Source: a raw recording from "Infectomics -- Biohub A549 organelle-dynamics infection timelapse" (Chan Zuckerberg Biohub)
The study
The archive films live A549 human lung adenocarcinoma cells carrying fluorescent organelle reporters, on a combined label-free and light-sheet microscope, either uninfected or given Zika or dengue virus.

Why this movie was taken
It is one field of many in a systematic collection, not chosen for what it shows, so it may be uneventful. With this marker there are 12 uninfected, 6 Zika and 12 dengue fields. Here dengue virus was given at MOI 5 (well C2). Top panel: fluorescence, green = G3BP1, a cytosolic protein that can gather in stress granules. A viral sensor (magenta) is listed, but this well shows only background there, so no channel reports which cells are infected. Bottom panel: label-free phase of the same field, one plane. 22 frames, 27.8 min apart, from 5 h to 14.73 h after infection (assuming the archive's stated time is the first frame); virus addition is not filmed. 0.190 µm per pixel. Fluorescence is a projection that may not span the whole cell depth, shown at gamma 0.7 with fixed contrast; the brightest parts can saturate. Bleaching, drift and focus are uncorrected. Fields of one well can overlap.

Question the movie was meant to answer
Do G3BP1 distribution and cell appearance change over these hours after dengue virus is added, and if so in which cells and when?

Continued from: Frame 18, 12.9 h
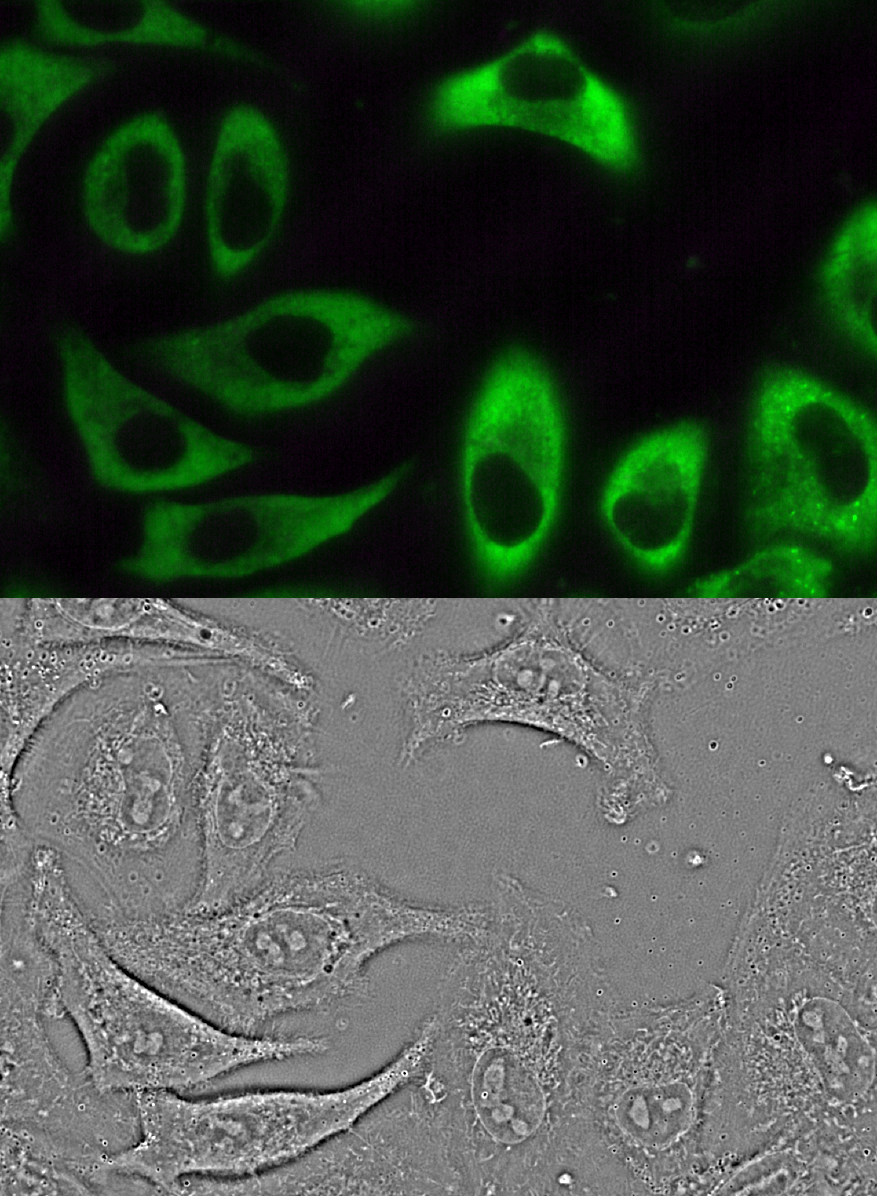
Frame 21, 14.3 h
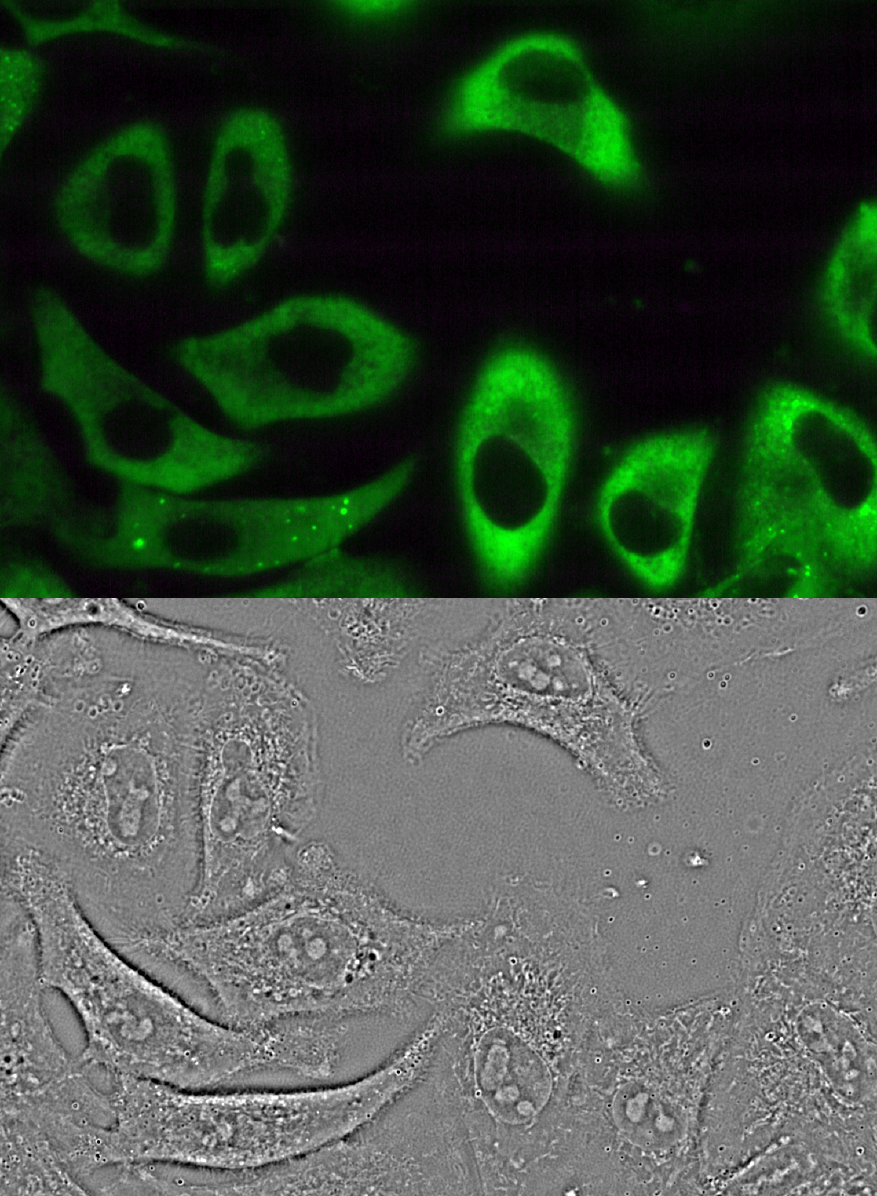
The lower migrating cell has abruptly condensed part of its G3BP1 into granules, the clearest stress-granule response so far. Its cytoplasm is smooth at 13.3 h, carries several compact dots by 13.8 h and has more and brighter ones by 14.3 h, while its median diffuse signal falls by about 14% from 13.3 to 14.3 h and its neighbours' does not, as expected if granules recruit from that pool. Stalled translation probably released mRNA past the threshold for condensation, but dengue sensing remains a guess. The cell stays elongated and attached.

In the right-hand pair the granules persist through 14.3 h, which supports true condensates over a passing flicker. In the upper cell some have enlarged or clustered beside the nucleus since 13.3 h, probably by growth and fusion, and fine puncta still cover the cytoplasm at 14.3 h. Its lower neighbour also keeps several bright ones. At 14.3 h the left-edge cell, smooth at 13.8 h, has many discrete puncta, and the right member of the upper-left pair shows fine specks.

The vacuolated cell withdraws its process from the bright cell by 13.8 h, then respreads, with G3BP1 still diffuse.

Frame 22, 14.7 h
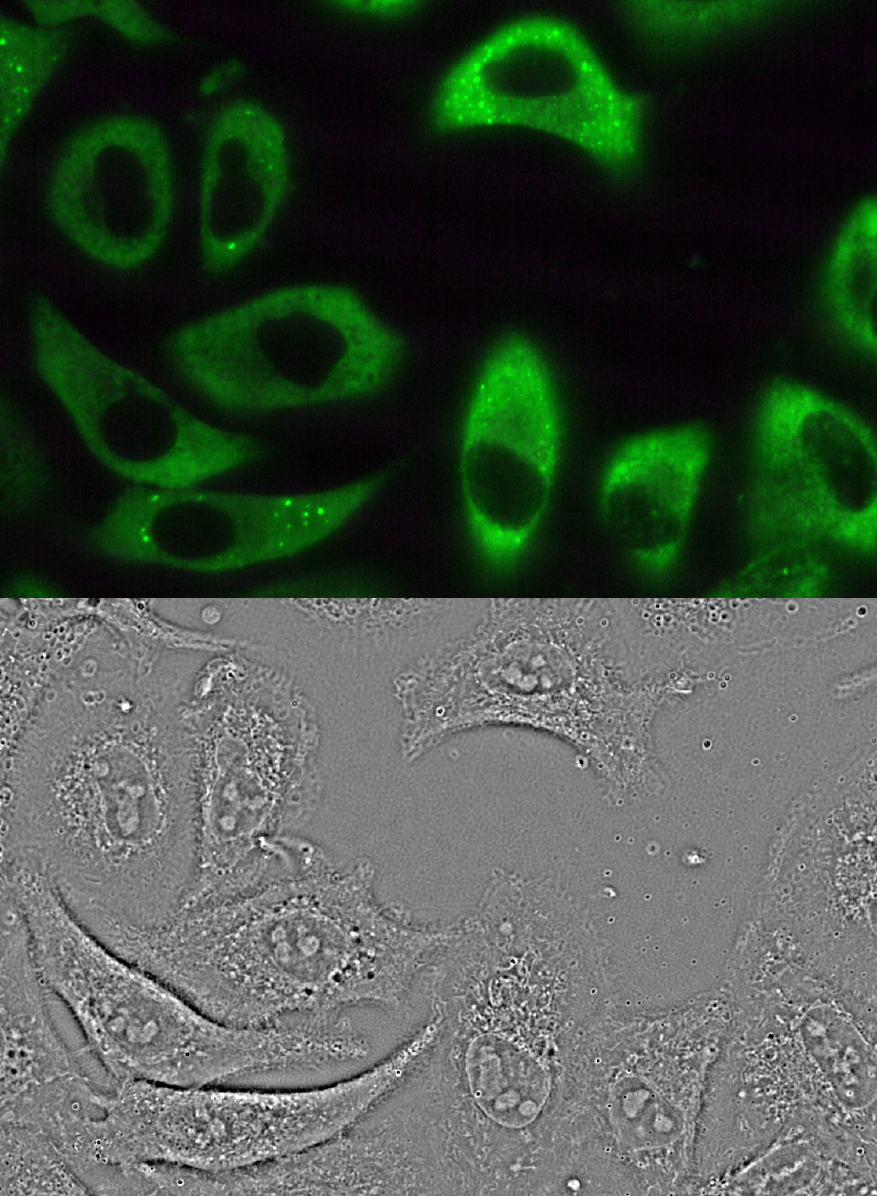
The G3BP1 response has spread to more cells. The upper cell, smooth half an hour ago and a daughter of the second division, now carries many bright puncta throughout its cytoplasm while staying spread and attached. The bright cell has gained fine peripheral dots. Granules persist in the left-edge cell, and in the right member of the upper-left pair they are now more distinct, one of them large beside the nucleus. The lower migrating cell's granules have lasted almost an hour, which supports true condensates. Stalled translation remains the likely cause, with dengue RNA sensing through PKR a plausible but unproven trigger.

The right-hand pair suddenly looks almost diffuse, with only a bright dot or two left in its lower cell. Nuclear edges there, in the adjacent daughter and in the bright cell have become hazier, so a focus shift could hide puncta in the pair, and could also exaggerate the sudden gains in the upper and bright cells. Disassembly as translation recovers is possible but cannot be claimed from this frame. In other work, dengue-infected hepatoma cells formed a few sporadically oscillating stress granules (PMC5225315).

The vacuolated cell, the lower-left cell, the left member of the upper-left pair and the other daughter of the first division still lack granules, so onset is staggered, from about 12.4 h onward. No cell rounds up or dies. Infection in individual cells remains unknown.

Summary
G3BP1 is an RNA-binding protein that stays dispersed while mRNAs are being translated. It condenses into stress granules when initiation stalls and ribosome-free mRNA accumulates. From 5 to about 12 h, these A549 cells kept G3BP1 diffuse in the cytoplasm, apart from occasional specks in the bright cell. Motility dominated this period: cells ruffled, extended and retracted processes, and formed probable macropinosomes. Two cells divided, one between 5.5 and 6.9 h and the upper cell between about 11.0 and 12.4 h, and the daughters in view respread normally.

Granules then appeared cell by cell. The right-hand pair, whose lower member is a daughter of the first division, showed puncta from 12.4 to 12.9 h, the lower migrating cell from 13.8 h, the left-edge cell from 14.3 h and the upper cell at 14.7 h, with finer dots in the bright cell and the right member of the upper-left pair. The vacuolated cell, the lower-left cell and the other first-division daughter stayed diffuse. Granule-bearing cells remained attached with no sign of death. Sensing of dengue RNA by PKR could stall translation this way, but the movie does not show the trigger.

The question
The movie answers this partly. G3BP1 distribution does change: it is diffuse at 5.0, 6.9 and 10.1 h, punctate in the right-hand pair at 12.9 h, and punctate in several other cells by 14.7 h, most clearly the upper, lower migrating and left-edge cells. Onset is staggered, and some cells show no granules by the end. Cell appearance changes through migration, division and vacuole turnover, with no lasting change that separates granule-bearing cells from the rest.

Whether dengue causes the granules is not settled. Infection is unmarked here. Two uninfected fields filmed the same way, both from one well, showed no comparable late wave, though one cell there carried a few specks from the start. A field in another dengue well did show granules late, from about 13 h. This fits a response to infection, but so few wells cannot exclude well-specific stress. In other work flaviviruses suppress stress granules (PMC5225315), so a cell without them may still be infected.

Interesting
1. The upper right-hand cell kept many puncta from 12.9 to 14.3 h, some clustering beside the nucleus, then almost none at 14.7 h. Its nuclear edge blurs at 14.7 h, so I have low confidence that they dissolved. Transience itself is credible: in a second field of this well one cell carried granules at 11.9 to 12.9 h and was smooth by 13.3 h. Hepatitis C infection drives such cycles through PKR and GADD34. Full z-stacks every few minutes, with a PKR inhibitor or GADD34 knockdown, would test this.

2. Granules differ between cells, even sisters. The weakly expressing lower migrating cell has compact dots and the strongly expressing upper cell has many, while of the first-division daughters one condensed G3BP1 and the other did not. Reporter level, stress age or virus inherited unequally could contribute. The difference is clear, its cause is not. Endogenously tagged G3BP1, co-stained for eIF3 or PABP and dengue double-stranded RNA, would test granule identity and its link to infection.

3. Large, low-density vacuoles matched gaps in G3BP1 and shrank over one to several hours; the largest went from about 8 to 1 µm² in section between 9.6 and 11.5 h. They are probably macropinosomes losing fluid. I am moderately confident. Fluorescent dextran uptake with and without EIPA, in infected and uninfected wells, would test identity and any viral effect.

